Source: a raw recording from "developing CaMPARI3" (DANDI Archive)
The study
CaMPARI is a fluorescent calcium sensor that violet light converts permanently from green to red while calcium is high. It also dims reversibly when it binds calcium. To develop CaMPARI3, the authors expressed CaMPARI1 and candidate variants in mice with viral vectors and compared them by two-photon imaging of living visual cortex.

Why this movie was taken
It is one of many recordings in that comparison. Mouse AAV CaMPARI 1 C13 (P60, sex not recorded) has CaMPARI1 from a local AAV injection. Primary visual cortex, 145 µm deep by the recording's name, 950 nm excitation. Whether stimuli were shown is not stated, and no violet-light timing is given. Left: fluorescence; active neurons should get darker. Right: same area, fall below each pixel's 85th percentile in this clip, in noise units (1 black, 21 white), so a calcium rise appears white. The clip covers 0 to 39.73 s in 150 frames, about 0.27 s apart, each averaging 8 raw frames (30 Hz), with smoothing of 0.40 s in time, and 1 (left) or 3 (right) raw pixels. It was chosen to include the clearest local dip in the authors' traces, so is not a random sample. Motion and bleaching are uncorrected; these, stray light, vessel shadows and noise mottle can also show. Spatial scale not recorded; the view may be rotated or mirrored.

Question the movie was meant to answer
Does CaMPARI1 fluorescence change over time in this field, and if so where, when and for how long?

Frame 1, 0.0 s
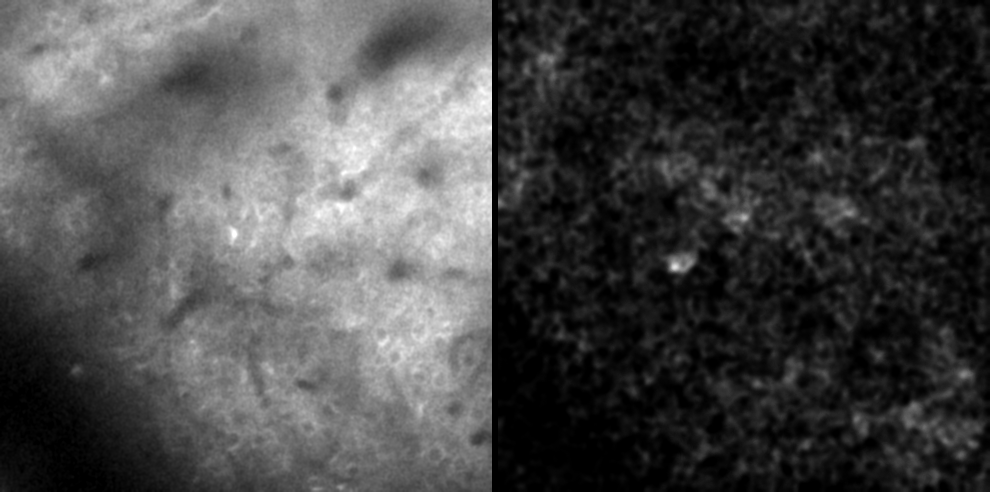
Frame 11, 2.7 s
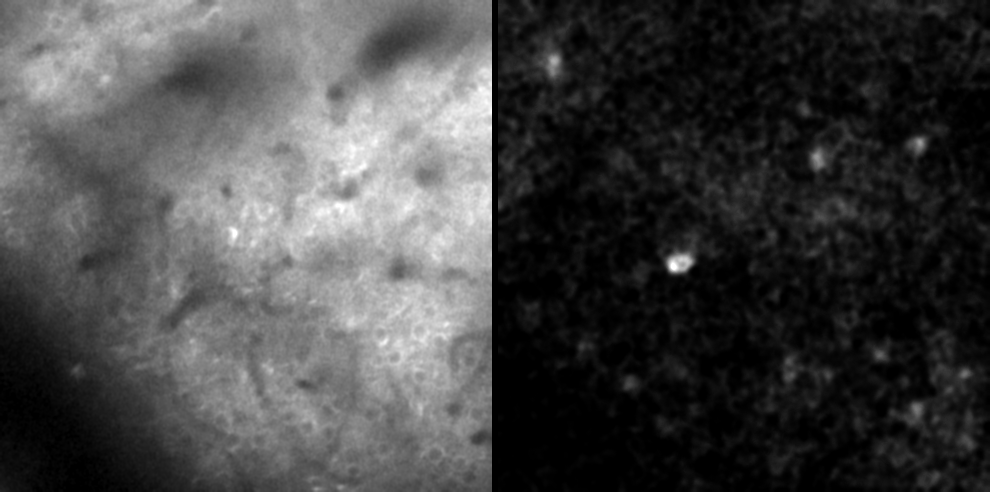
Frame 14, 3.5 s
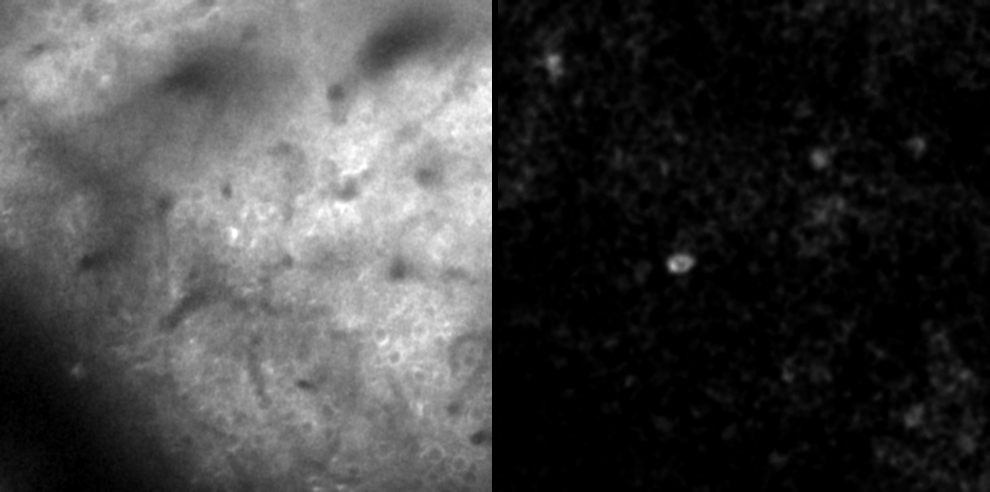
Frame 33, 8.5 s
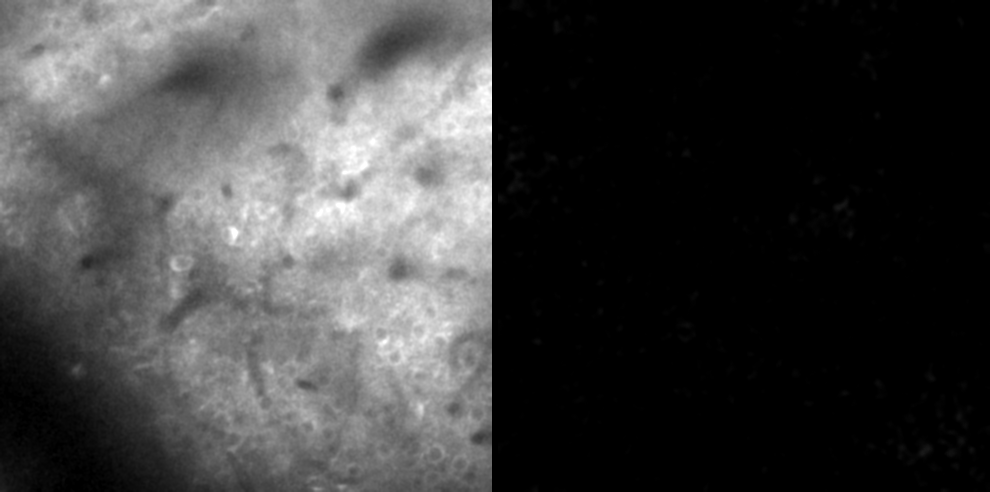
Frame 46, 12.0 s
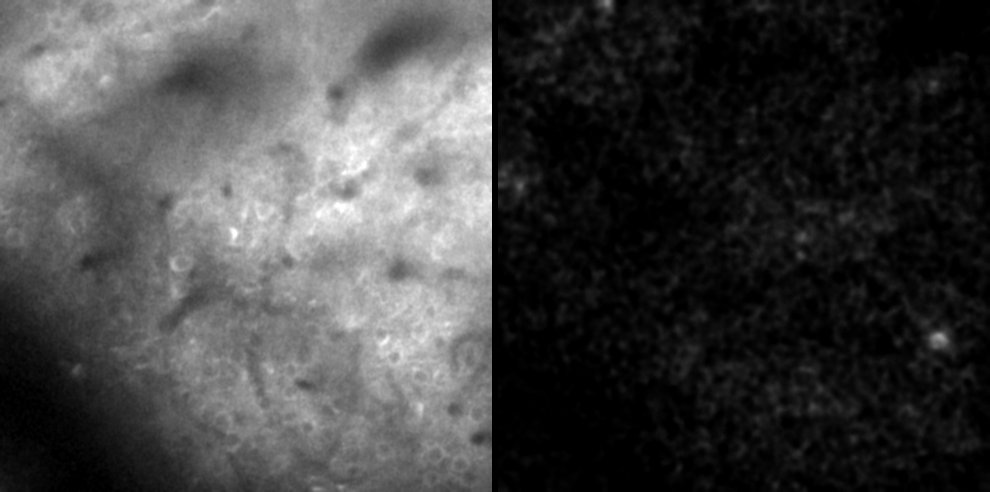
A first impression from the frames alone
A 12 s clock can be read from the fluorescence although no stimulus is recorded. Seen: diffuse dips begin near 10.8, 22.9 and 34.8 s, and the dominant neuron starts about half a second after each. The dips already present at 0 s fit an earlier onset just before the clip. Inference: this regularity and the matching phase in other recordings noted earlier point to an external drive, probably a visual stimulus. The file would then hold recoverable trial structure despite its missing metadata.

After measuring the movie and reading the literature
Visual-stimulus timing shows in unlabelled brain movies
In six recordings from four mice, 17 of 21 brain-wide-in-view dimmings began within a second of the same point in a 12-second cycle counted from the start of each file, which fits the 4-seconds-on, 8-seconds-off moving-stripe display published for an earlier version of this sensor, although no stimulus log exists to prove it.

What cannot be tested comes first: there is no stimulus log, stimulus-free recording or sensor-free channel here. The rhythm is seen; its visual cause is inferred.

The field dims by about 4% in 3 of 3 full cycles, starting 12.1 and 11.9 s apart, and is already dim at the start. The dominant neuron follows in 3 of 3 onsets by 0.24-0.74 s, depending on the threshold, close to sampling and smoothing limits.

Three dips alone would be weak evidence for a clock, so each clip was placed at its position in its own recording. Six movies from four mice then share one period, 12.00 s, and nearly one phase; random placement reached this in 0 of 20,000 draws. Counting dips without assuming phase, 17 of 21 begin within 1 s of 8.4 s in the 12 s block, against 3.5 by chance; without the main movie, which set the reference, 14 of 18. The movie labelled visual stimulation gives 5 of 5. Mouse C5 gives only 4 of 7.

Processing did not make it. Smoothing of 0.4 s cannot create a 12 s cycle. Clips were chosen to contain a strong dip, but they start at scattered points in the cycle, and agreement holds in raw-file time (0.99), not clip time (0.36). The right panel's baseline is not used in these measurements.

The likely driver is ordinary. The nearest paper opened, PMC6202339, imaged CaMPARI2 in mouse V1 at 950 nm with 4 s gratings and 8 s blank. PMC9871923 reports CaMPARI1 dimming to 4 s gratings with 4 or 8 s grey. Diffuse responses are expected, since V1 neuropil responds reliably to gratings (PMC5519560).

Artefacts fit less well. The fall scales with baseline, unlike added monitor light. Local contrast, immune to uniform gain changes, also drops in phase in 45 of 60 variable spots, but only 3 of 10 in rec_15977347. Estimated movement does follow brightness in the main movie (r 0.92 and -0.86), though its 12 s part is only 0.14 pixel; focus shifts and blood absorption were not separated.

Other results against the reading: 9640 frames hold 26.8 such cycles, not the expected 40, and a count of single-cycle cells did not show direction tuning.

What is left as new is practical and small: in these six excerpts 17 of 19 expected onsets could be located within a second. Extension to the rest of the dataset is untested.

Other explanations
1) Intrinsic slow rhythm (2% as the main cause): would not keep file phase across four mice, but may explain the 4 of 21 off-phase dips. 2) Tissue or focus movement (3% as the main cause): this measurement partly goes against me. In the main movie, estimated shift follows field brightness (r 0.92 in y, -0.86 in x; 12 s amplitude 0.14 px, R2 0.65), and 12 s shifts also occur elsewhere, up to 0.31 raw px in 15977347 and 1.3 displayed px (0.4 raw px) in the threefold-enlarged 15977578. Sub-pixel lateral shift is too small for a 4% field fall, but small focus shifts were not measured, and whether movement or changed contrast produces the estimate is unknown. Movement locked to a stimulus would still need the clock. 3) Additive monitor light (under 2%): the change is a dimming and is proportional to baseline (slope -4.65%, intercept 8.5 units, r -0.84). 4) Laser or detector gain locked to acquisition (2-3%): could give a proportional global fall and the dark corner's dimming, but not the local-contrast drop (45 of 60 spots). It is least excluded for 15977347, 3 of 10. 5) Stimulus-driven blood absorption: not separated; may add to the diffuse dip and vessel-region dimming, but has the same external driver. 6) Photoconversion light: no flash seen in sheets viewed; under 1%, no light log.

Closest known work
Nearest: PMC6202339 (opened, passages): CaMPARI2 in mouse V1, 950 nm, 4 s grating then 8 s blank, the same 12 s cycle; differs in sensor version. Its Fig. 4b caption (fluorescence changes of four example cells) suggests stimulus-locked traces. PMC9871923 (opened, passages): CaMPARI1 and CaMPARI2 in V1, 950 nm, 30 frames/s, 4 s gratings with 4 or 8 s grey, fluorescence falls during stimuli in some neurons; Fig. 4A caption suggests example traces; same sensor and behaviour, not stated to be these recordings. PMC5519560 (opened, passages): grating-evoked neuropil responses in V1, more reliable than cells and stronger under light anaesthesia; other sensors. PMC10570384 (not opened; abstract): photoconversion snapshots. Left as new: only that trial onsets can be estimated from these unannotated files.

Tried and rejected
Direction tuning from single-cycle cells: the count did not support it. Main movie 76 dipping spots (40 single-cycle) in the inferred window versus 34-62 dips (21-33) in shifted windows with three trials, 35 (21) with two; 15977341 62 (30) versus 41-58 (23-42); 15977368 54 (30) versus 12-49 (11-31); 15977345 326 (171) versus 291-337. Example cells that dip in one cycle exist but were picked for large dips. An 8 s cycle, suggested by 9640 = 40 x 241, is rejected (coherence 0.005). Excerpt placement as a cause is rejected: clips start at 0.0, 3.9, 5.9, 9.6, 10.3 and 10.4 s mod 12, and phase agreement is 0.99 in raw-file time but 0.36 in clip time. Search on recovering stimulus timing from fluorescence found nothing on point.

